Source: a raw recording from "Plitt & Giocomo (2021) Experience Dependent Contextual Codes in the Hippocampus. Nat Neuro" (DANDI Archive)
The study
Head-fixed mice run virtual-reality linear tracks whose appearance can be blended between two extremes (morph 0 and 1) while hippocampal CA1 is imaged through an implanted cannula. Groups differ in which morphs they saw in training; the authors ask how prior experience shapes CA1 representation of position and context.

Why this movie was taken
One of many recordings, not chosen for its content. Awake male mouse R3 (CaMKII-cre hemizygous), rare morph group, trained largely on the extremes. Two-photon imaging of the CA1 pyramidal cell layer; GCaMP6f in excitatory neurons (retro-orbital AAV-PHP.eB-EF1a-DIO-GCaMP6f) brightens as calcium rises. Left: fluorescence. Right: same field, rise above each pixel's clip median divided by local noise; bright spots are active cells, fine speckle is noise. Clip 0-44.95 s, 140 frames, each averaging 5 raw frames (about 0.32 s), aligned and smoothed over neighbouring frames, so fast events are blurred. Scale not recorded; view may be rotated or mirrored. Lap 83 (morph 0.5) 2.8-18.8 s; lap 84 (morph 0) 20.8-36.5 s; lap 85 (morph 0) from 38.4 s. Rewards 11.1 and 29.0 s; licking 9.6-14.7 and 25.3-32.7 s. Near-zero speed about 12-14 and 30-32 s.

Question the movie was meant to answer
Which cells become active, and when, relative to track position, lap, morph, running and reward?

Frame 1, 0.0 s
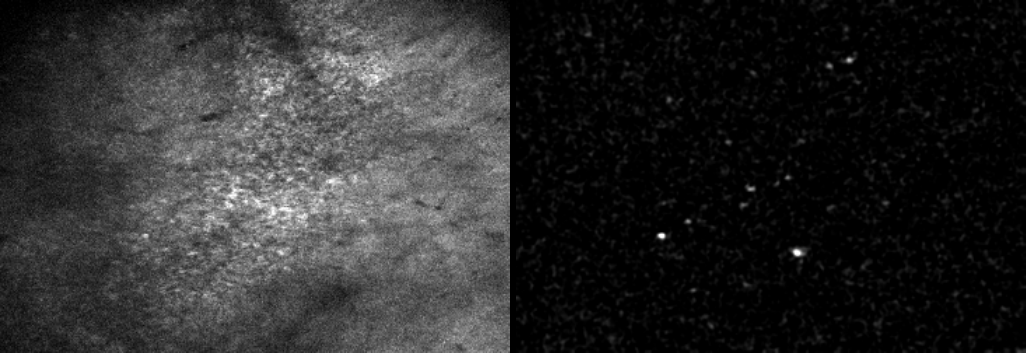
The CA1 pyramidal layer is a thin, densely packed sheet of excitatory neurons, and here their GCaMP6f-filled somata form the granular band crossing the field. The smoother tissue on either side is probably where the curved layer leaves the focal plane and dendrites and axons of neighbouring strata dominate; the dark streaks are probably blood vessels. Pyramidal cells integrate input from CA3 and entorhinal cortex under strong local inhibition, so in other work most stay quiet while a few place cells fire in bursts at particular track locations. Each burst admits calcium through voltage-gated channels, and GCaMP6f reports it as a rise that takes longer to decay than the spikes themselves. The experiment asks whether those cells keep, shift or lose their fields when an intermediate morph 0.5 lap gives way to familiar morph 0 laps, and how reward and stopping alter activity.

Right now CA1 is in a sparse state, before lap 83 begins. Two well-separated cells carry strong calcium signals, a handful of others are weakly raised, and the rest are near their baseline. The two strong signals may be the decaying remains of firing before the clip started, so this frame alone cannot tie them to a position or context.

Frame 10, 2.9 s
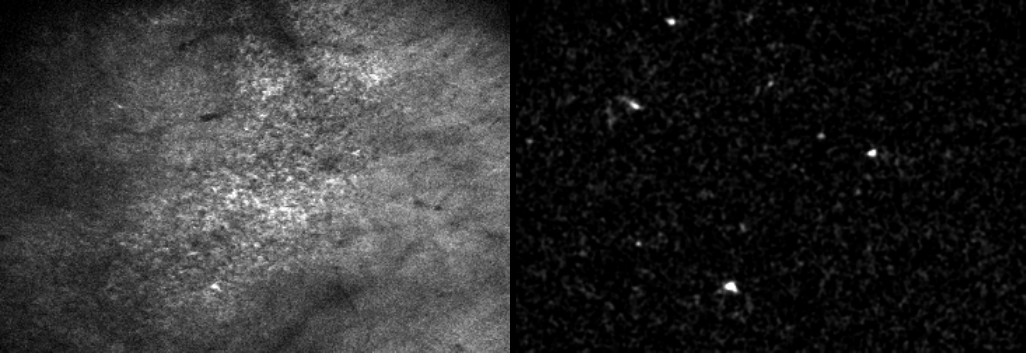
CA1 hands activity from one small set of cells to another as the animal leaves the between-lap period and enters lap 83. The two cells active at the start fade over roughly the first second or two without rekindling, which fits the idea that they were carrying leftover calcium from earlier firing. A pyramidal cell in the middle of the dense band then rises by 0.6 s, stays strong through 1.3 s and is gone by 2.6 s. This is probably one burst of spikes followed by calcium clearance and GCaMP6f unbinding.

By 1.9 s other scattered cells are briefly active, and at lap onset a different set dominates, led by a cell at the band's edge. That cell was already rising at 2.6 s, just before the lap began, so temporal smoothing leaves open whether lap-start cues, running or between-lap activity drives it. An elongated signal outside the band may be a dendrite or a tilted soma. Neighbours are not firing together, as expected of sparse CA1 coding, but repeat laps are needed to call any of these place cells.

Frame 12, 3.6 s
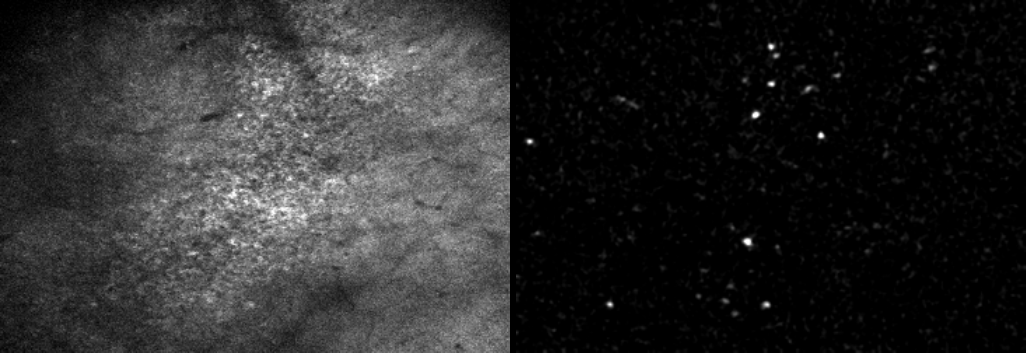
CA1 replaces its lap-onset ensemble with a larger one in under a second, as lap 83 gets going. The leading cell at the band's edge is still strong at 3.2 s but almost gone by 3.6 s, and two other lap-onset cells fade with it. Their firing therefore probably ended around the start of the lap, leaving calcium to clear.

About eight cells replace them, in staggered order. A mid-band cell, faint at 2.9 s, and others toward one end of the band are clearly active by 3.2 s, while a cell deeper in the band and several more strengthen by 3.6 s. Such staggering would suit place cells with successive fields near the track start, but a shared response to running or the scene's appearance is also possible. The same cells returning about 0.8 s into laps 84 and 85, at similar positions, would favour place coding.

The fading elongated signal has narrowed to a thin line, favouring a dendrite over a tilted soma.

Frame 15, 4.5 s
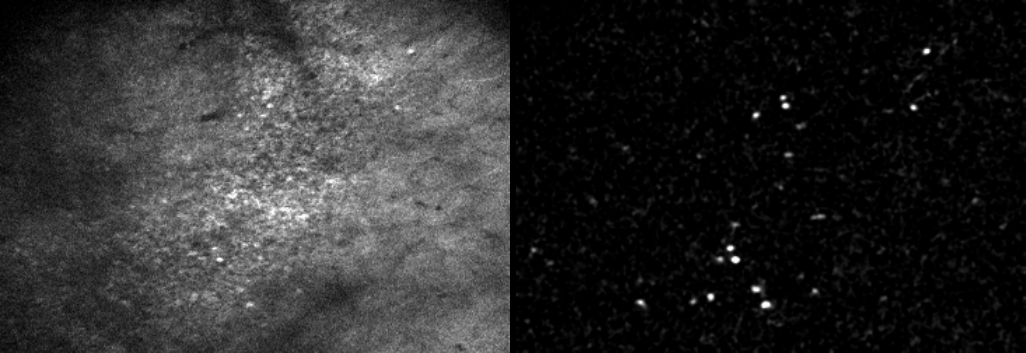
CA1 keeps passing activity to new cells as lap 83 continues, and more cells are now active together, about ten. Three of the earlier group fade quickly by 3.9 s. The strong deeper cell lasts until 3.9 s, then drops sharply by 4.2 s, so its burst was probably short. As it falls, two cells close beside it, faint at 3.9 s, become strong and stay so at 4.5 s. Another cell nearby, already weak at 3.6 s, peaks and persists throughout, suggesting longer firing or a wider field.

New partners appear beside active cells at 4.5 s, giving three close pairs. This qualifies my earlier remark that neighbours do not fire together. In other work, CA1 place fields show little or only weak anatomical clustering, so chance in a densely packed layer, or shared input, could explain the pairs. The ordered handover fits successive fields along the track, but elapsed time or speed could also drive it.

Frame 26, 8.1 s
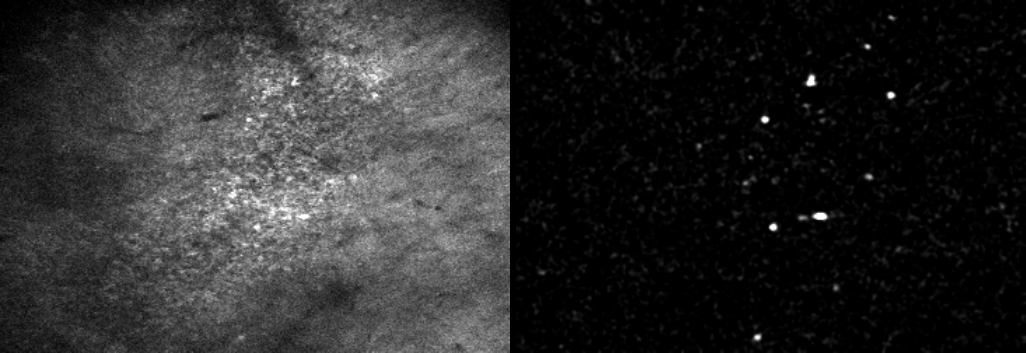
CA1 completely replaces its ensemble as the animal advances through lap 83, and briefly becomes sparser on the way. Of the three close pairs, one falls away together by 5.2 s and another fades together by 5.8 s. In the third, one cell drops out by 5.2 s while its partner stays strong, so at least these neighbours did not share one continuing drive.

Only scattered, mostly weak cells are active at 5.8 s. A new sequence then builds: one cell is strong at 6.5 and 6.8 s, another rises at 6.8 s and is gone by 8.1 s, and a third, faint until 6.8 s, stays strong from 7.4 s. By 8.1 s about seven cells are strong. Such overlapping, seconds-long turns fit successive place fields, though elapsed time or changing speed remain possible. Reward is 3 s away, so anticipation cannot be excluded.

One elongated mid-band signal flickers before brightening at 8.1 s; adjacent somata or residual motion of bright cells could both explain it.

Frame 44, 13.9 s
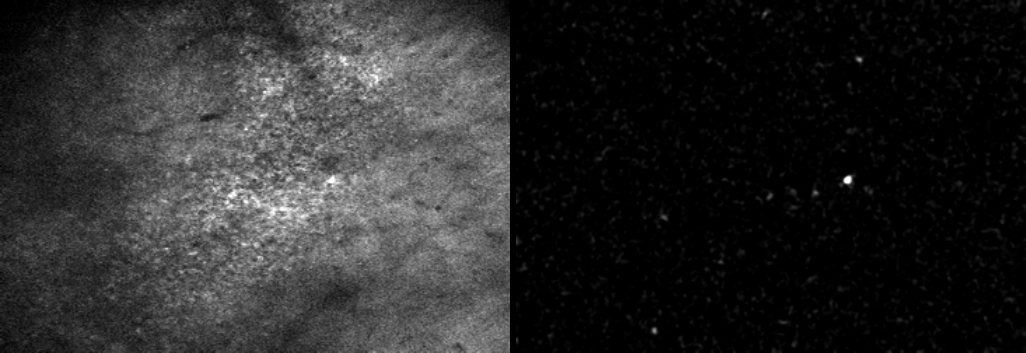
CA1 hands activity through the approach to reward, then collapses to two strongly active cells as the animal stops. Most of the 8.1 s ensemble is weak or gone by 9.1 to 9.4 s and replaced by 10.0 s. Some newcomers outlast a typical single-burst signal: one deeper cell is active from 9.1 to 12.0 s, and another toward the band's end from 9.4 to 12.0 s. Slowing, from about 31 to 7 cm/s, may simply keep the animal inside their fields longer.

Two adjacent cells are active together at 11.0 s, around reward; by 12.0 s one is gone and its neighbour strong. That neighbour and a distant cell both climb between 10.7 and 11.3 s, too close to reward at 11.1 s to order under the smoothing, and by 12.6 s they dominate alone. The distant one fades by 13.9 s, but the neighbour dips slightly at 13.3 s and recovers, so it probably keeps firing rather than just clearing calcium.

Sparsity at rest fits place-driven firing losing its movement-related drive. The animal stands near 290 cm throughout, so the persistent cell could be a place cell held inside its field, since some CA1 place cells keep signalling location during immobility (PMC13400744), or could encode consumption, licking or the stop. Its return near 29 to 32 s would support a link to this episode, but would not separate these.

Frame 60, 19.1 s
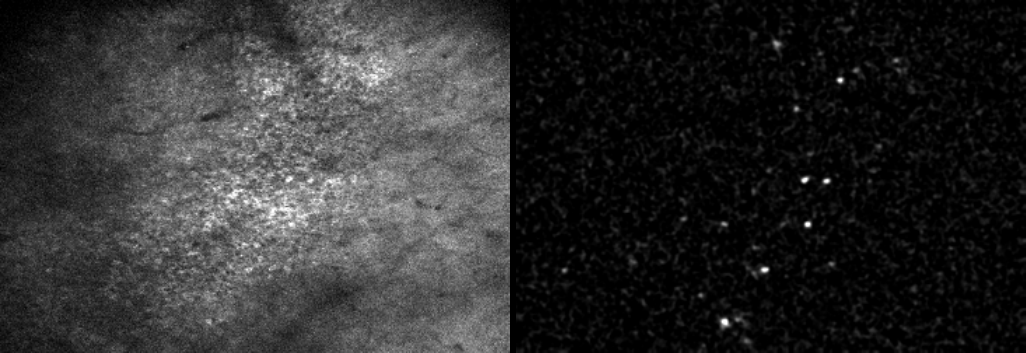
CA1 returns from its sparse stop state to sequential activity as the animal leaves the reward area. The persistent cell stays strong at 14.9 s, after the stop and licking have ended, with almost no other strong activity. It weakens by 15.5 s and is gone by 16.5 s, so it may have been tied to reward location or to the stop and licking, with calcium outlasting its firing.

At 15.5 s, about five other cells have joined it, two very strongly. This fits place-related drive returning with movement, though the lag after the stop suggests the animal may first have had to gain speed or move into new fields. By 16.5 s a mostly different group is active, including a close neighbour of the persistent cell, while one early recruit fades more slowly. Activity thins to two clear cells at 17.5 s, then another set rises by 18.1 s. One of these cells remains active at 19.1 s, just after lap 83 ends, alongside newcomers, so the handover crosses the lap boundary. These newcomers could reflect late-track fields or the between-lap period.

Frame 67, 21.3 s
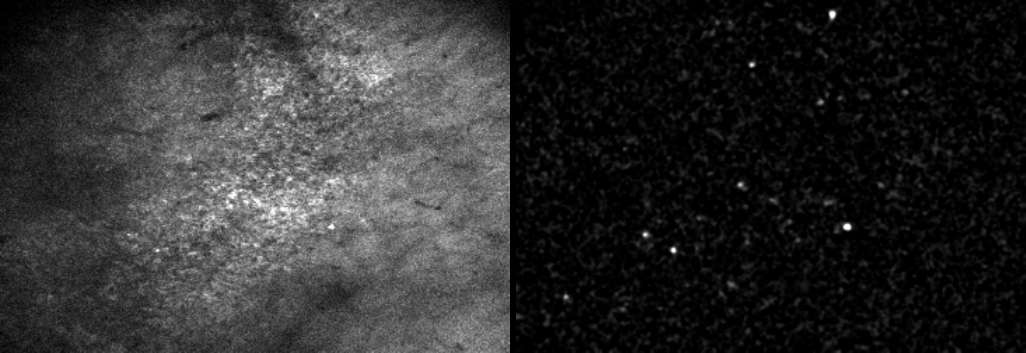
CA1 lets its late-lap ensemble die away, passes through a very sparse state between laps, then recruits a new set as lap 84 begins in morph 0. Most cells active at 19.1 s are weak or gone by 19.7 s, as expected if their firing ended around the close of lap 83. Two adjacent cells hand over instead: one fades as its neighbour peaks at 19.7 s, so even close neighbours have separate timing.

One cell at the band's margin dominates the gap, rising at 19.4 s, strong from 19.7 to 20.7 s and fading by 21.0 s. It probably keeps firing between laps, perhaps signalling that state or the end of the track.

A cell at the opposite edge of the band, faint at 20.7 s, is strong at 21.0 and 21.3 s, and several scattered cells join by 21.3 s. This repeats lap 83's broad timing but not its members: none of the cells that led lap 83's onset is active here. A change of ensemble with the change from morph 0.5 to morph 0 would look like this, although a single lap-to-lap comparison cannot exclude ordinary variability.

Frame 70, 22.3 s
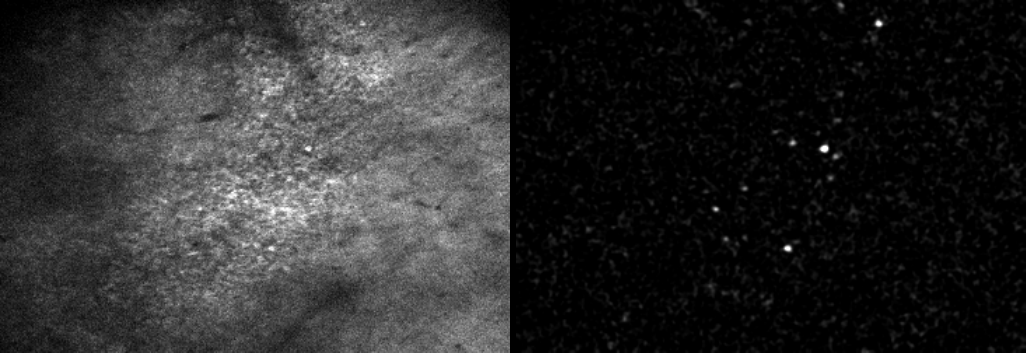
CA1 replaces its lap-onset ensemble within about a second as the animal moves into lap 84. The strong cell at the band's edge weakens at 21.7 s and is gone by 22.0 s, so its firing probably stopped near 21.3 s, leaving calcium to clear. Most other onset cells fade too, some by 21.7 s and others by 22.0 s.

Three new cells take over in staggered order. A deeper cell, faint at 21.7 s, is clear by 22.0 s. A mid-band cell starts weakly at 22.0 s and becomes strongest by 22.3 s, when a third, near the band's end, also strengthens. Weaker signals flank the mid-band cell, perhaps neighbours beginning to fire. Elsewhere, one of two adjacent cells fades as its partner persists briefly, again separating neighbours' timing.

This early turnover has the pace of lap 83 and fits successive place fields, but the ensemble is smaller and made of different cells: none of those strong over this first stretch of lap 83 reappears. The animal runs both stretches continuously, faster here, and a speed difference could change how many cells appear more easily than it could replace them all. Morph-dependent recruitment is therefore the likelier reading, though it rests on one pair of laps.

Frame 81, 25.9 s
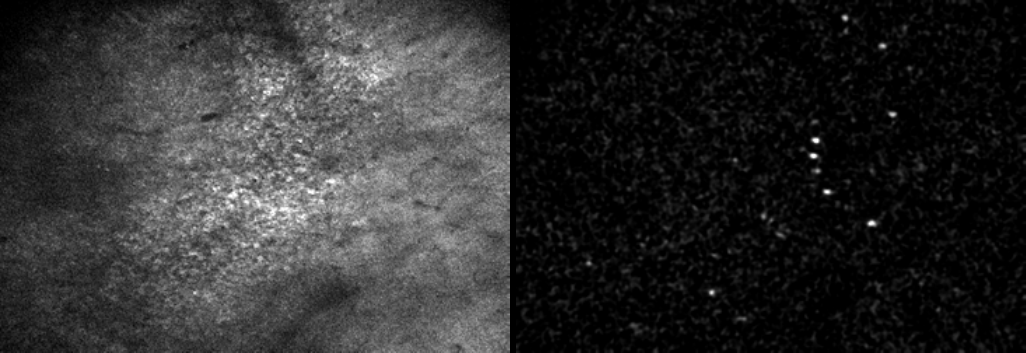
CA1 runs through several small ensembles in about three seconds, then builds a larger one as the animal slows in lap 84 and licking begins. The dominant mid-band cell stays strong to 23.0 s and is faint by 23.6 s, when a close neighbour is active. Other cells, strong at 23.6 and 23.9 s, are gone by 24.6 s. This quick turnover fits short bursts as the animal crosses successive place fields, though speed or elapsed time could still pace it.

A cell strong from 24.6 s outlasts most of these and is weakening by 25.9 s. Further along the band, two close cells appear together by 25.2 s and strengthen by 25.9 s, with a weaker third cell next to them, so some neighbours here do share timing.

Mean speed falls from about 59 to 19 cm/s around 24 s and licking starts near 25.3 s, too close to these onsets to separate anticipation, slowing and position. Licking begins roughly 60 cm before the reward site here, against about 30 cm in lap 83, so a cell that followed licking rather than position should fire earlier on the track. That comparison fails for want of shared cells, as almost none of those active over the same stretch of lap 83 reappears.

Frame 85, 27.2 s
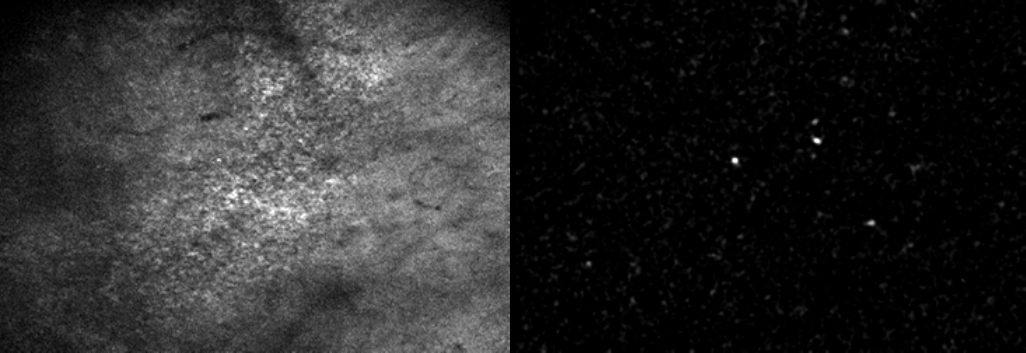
CA1 narrows from a broad ensemble to two dominant cells as the animal licks on toward the reward, still about 2 s away. The longer-lasting cell that was weakening at 25.9 s is gone by 26.5 s. The two close neighbours that rose together now separate: both weaken by 26.8 s, then one is strong again at 27.2 s while the other has nearly vanished. The survivor probably fired again, though its signal is slightly displaced and elongated, so an overlapping neighbour could contribute.

A more distant cell, barely detectable at 25.9 s, is clear by 26.2 s and stays strong through 27.2 s, suggesting sustained firing. Most other active cells fade by 26.8 to 27.2 s. A drop in background speckle may exaggerate this, but not the differences between cells.

Licking continues throughout, so it alone cannot sustain the cells that fade. Successive place fields remain plausible, while the persistent cell could instead signal reward approach or slowing.

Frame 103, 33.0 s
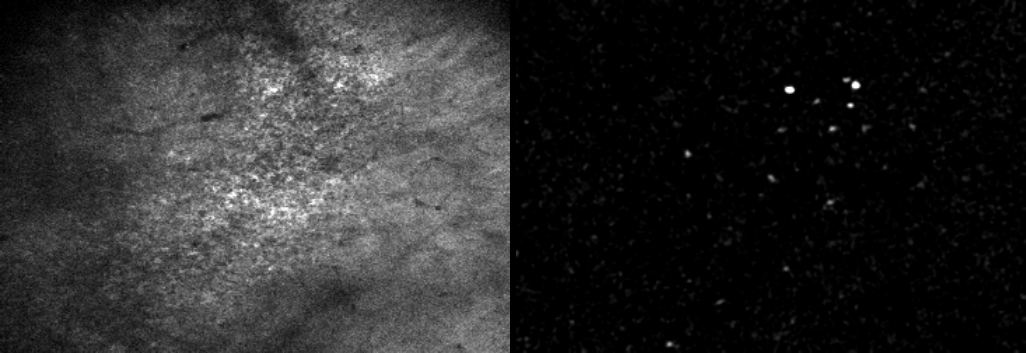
CA1 concentrates its activity in one very strong cell on the approach to reward, broadens at reward, falls almost silent late in the stop, then restarts as the animal moves off. Both cells dominant at 27.2 s are faint or lost by 28.1 s. A cell near the band's end replaces them, very strong from 27.5 to 28.8 s over roughly the last 20 cm, and fades at 29.1 s just as reward comes. It therefore did not signal consumption; a field there, slowing or expectation all fit.

About eight cells are active at 29.1 s. Two others, one far from the dense band's centre, dominate from about 29.8 to 30.7 s and are faint by 31.0 s. Almost nothing is strong from 31.0 to 32.0 s despite continued licking. Both cells that held through lap 83's stop stay at baseline, although the animal again stands and licks after reward, within about 4 cm of the same place (294 against 291 cm). Place, licking and immobility are thus not sufficient to drive them; morph or trial variability must contribute.

Two cells rise at 32.0 s, one of them strong by 32.3 s while licking still continues, so the restart does not wait for licking to end. By 33.0 s a group near one end of the band is active. At least three of its weaker members were active around reward and silent during the stop, probably because the animal was still within their fields and movement-related drive returned. The two strongest were silent at reward and join only at the restart.

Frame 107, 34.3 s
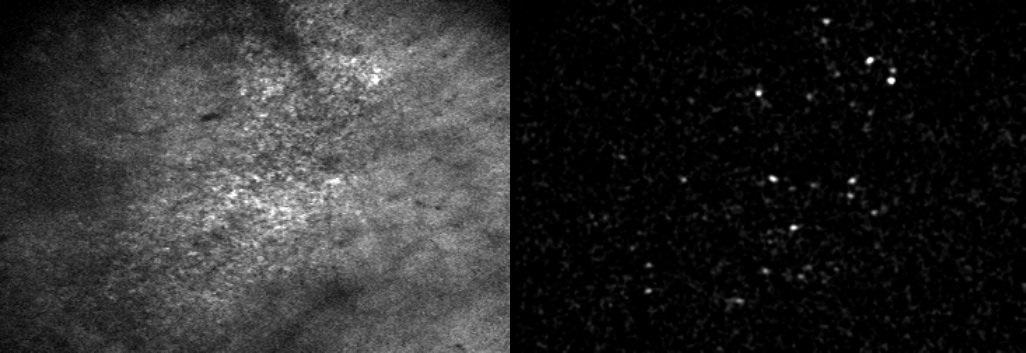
CA1 moves from the restart group to a larger, more scattered sequence as the animal travels on from the reward site in lap 84. The two strongest restart cells hold their signal to 33.3 s, weaken by 33.6 s and are nearly gone by 34.0 s. Neither had been active at reward, so they did not resume interrupted firing as their weaker companions may have done; a field just beyond the reward site or a transient response to starting to run would both fit.

A mid-band cell, faint at 33.0 s, is strong from 33.3 to 34.0 s and weakening by 34.3 s. Others follow in staggered order: a deeper cell and one beside a fading restart cell are clear by 34.0 s, as are cells near the band's end. There, one of two nearby cells is strong at 34.0 s and the other overtakes it by 34.3 s, so neighbours again have separate timing.

Licking ended before this turnover, so it is not pacing the handover. Successive place fields remain the simplest explanation, but speed and elapsed time are not excluded.

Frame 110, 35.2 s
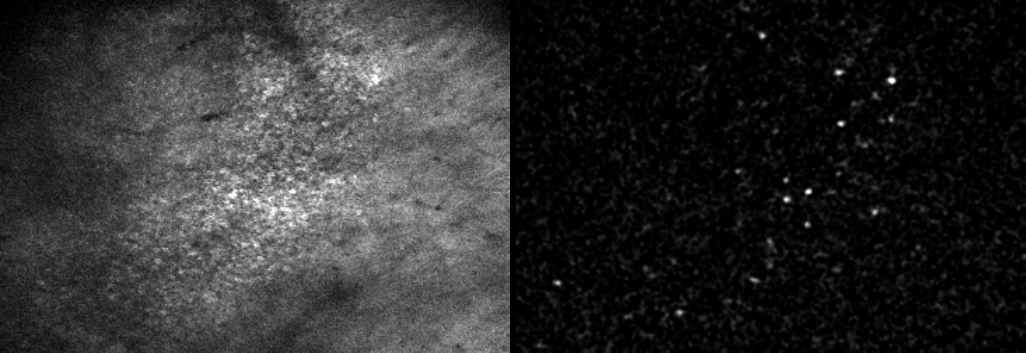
CA1 passes activity through overlapping turns as the animal nears the end of lap 84, about 1.3 s away at 35.2 s. Three cells that were strong at 34.3 s fade within roughly 0.3 to 0.6 s, so they had probably just stopped firing. Two close neighbours in the band instead stay active together at 34.6 s and decline together by 35.2 s, the shared timing most pairs have lacked. A cell near the band's end outlasts them all, strengthening at 34.6 s and only weakening slightly by 35.2 s, which suggests repeated firing or a wider field.

Newcomers are staggered: one near that persistent cell rises at 34.6 s, another and a mid-band pair follow at 34.9 s, and a further mid-band cell joins by 35.2 s.

At the same distance along lap 83, near 385 cm, only two to five cells were clear; about ten are active here. The animal runs both stretches at similar speed (about 50 and 57 cm/s), so position and speed do not readily explain the difference, leaving morph or trial variability. Successive late-track fields remain the simplest reading of the sequence itself.

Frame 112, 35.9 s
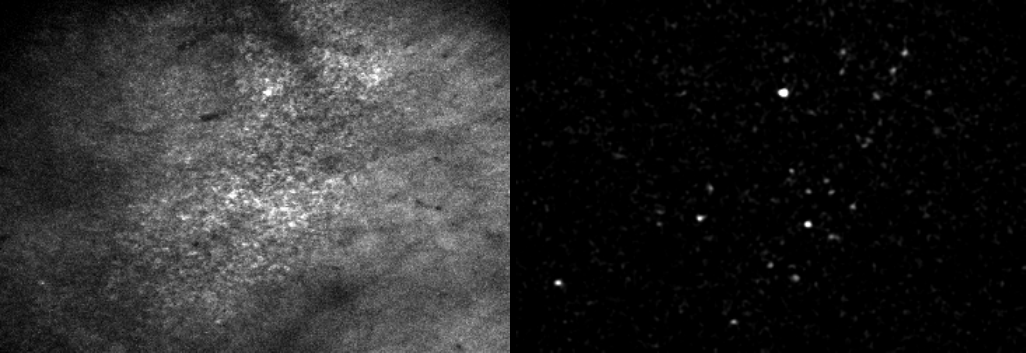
CA1 narrows from about ten active cells to three strong ones as the animal covers the last stretch of lap 84, with the lap end about 0.6 s away. The long-lasting cell near the band's end finally drops sharply by 35.6 s, leaving only faint signals there, so its firing probably stopped near 35.2 s. The mid-band pair that rose together now separates: one cell is nearly gone by 35.6 s, while its partner holds until then and fades by 35.9 s.

A cell undetectable at 35.2 s is strong by 35.6 s and dominates at 35.9 s, bright enough to stand out in the raw fluorescence, so it is probably firing a sustained burst. Two cells already weakly active, one mid-band and one far outside the dense band, peak around 35.6 s and remain clear. The mid-band one was also active near the end of lap 83, from 18.1 to 19.1 s, when the animal had reached a similar distance. It is one of the few cells shared by the two laps, which suggests that the end of the track, or its approach, keeps part of its code across morphs. Late-track fields fit, but end-of-lap signalling is possible; whether the dominant cell outlasts the lap end at 36.5 s should help separate these.

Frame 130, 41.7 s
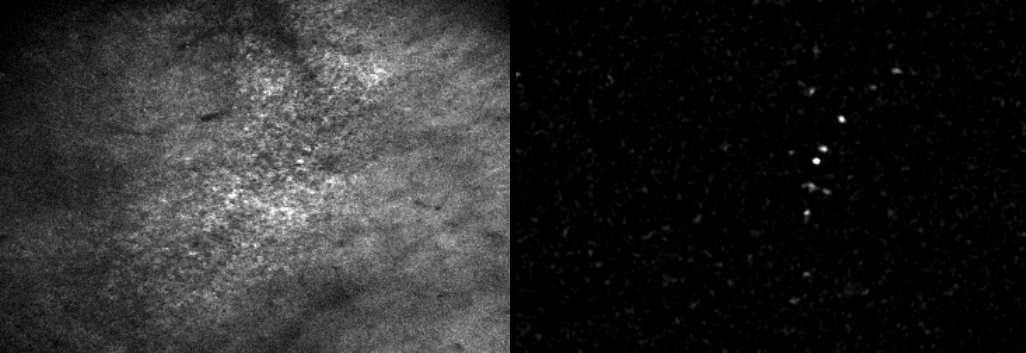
CA1 swaps its late-track cells for small between-lap groups, then runs through much of the same sequence as lap 84 as the animal enters lap 85, again morph 0. The dominant cell at 35.9 s is gone by 36.9 s, 0.4 s after lap 84 ended, so it probably stopped firing before or around the lap end; this argues against sustained between-lap signalling and favours a late-track field.

From 37.5 to 38.5 s one of the two leading cells is the margin cell that dominated the previous gap, so it now has two gaps to its credit and probably signals the between-lap period or the approach to a new lap. By 38.8 s two others lead, both also active at the start of lap 84.

Within lap 85 the mid-band cell that dominated lap 84 at 22.3 s is strong from 39.8 to 41.4 s, and the same close neighbour follows it, dominating by 41.7 s. Cells at the band's end and far outside the band also return in the same order. Of about 16 cells strong over the first 200 cm, some ten fired within about 35 cm of the same place in lap 84, and only one did so in lap 83. This is what stable place cells would do within morph 0. The animal covers this stretch at similar speed in both laps, so distance and elapsed time are not yet separated, and a third nearby cell that rises by 41.7 s has no earlier match.

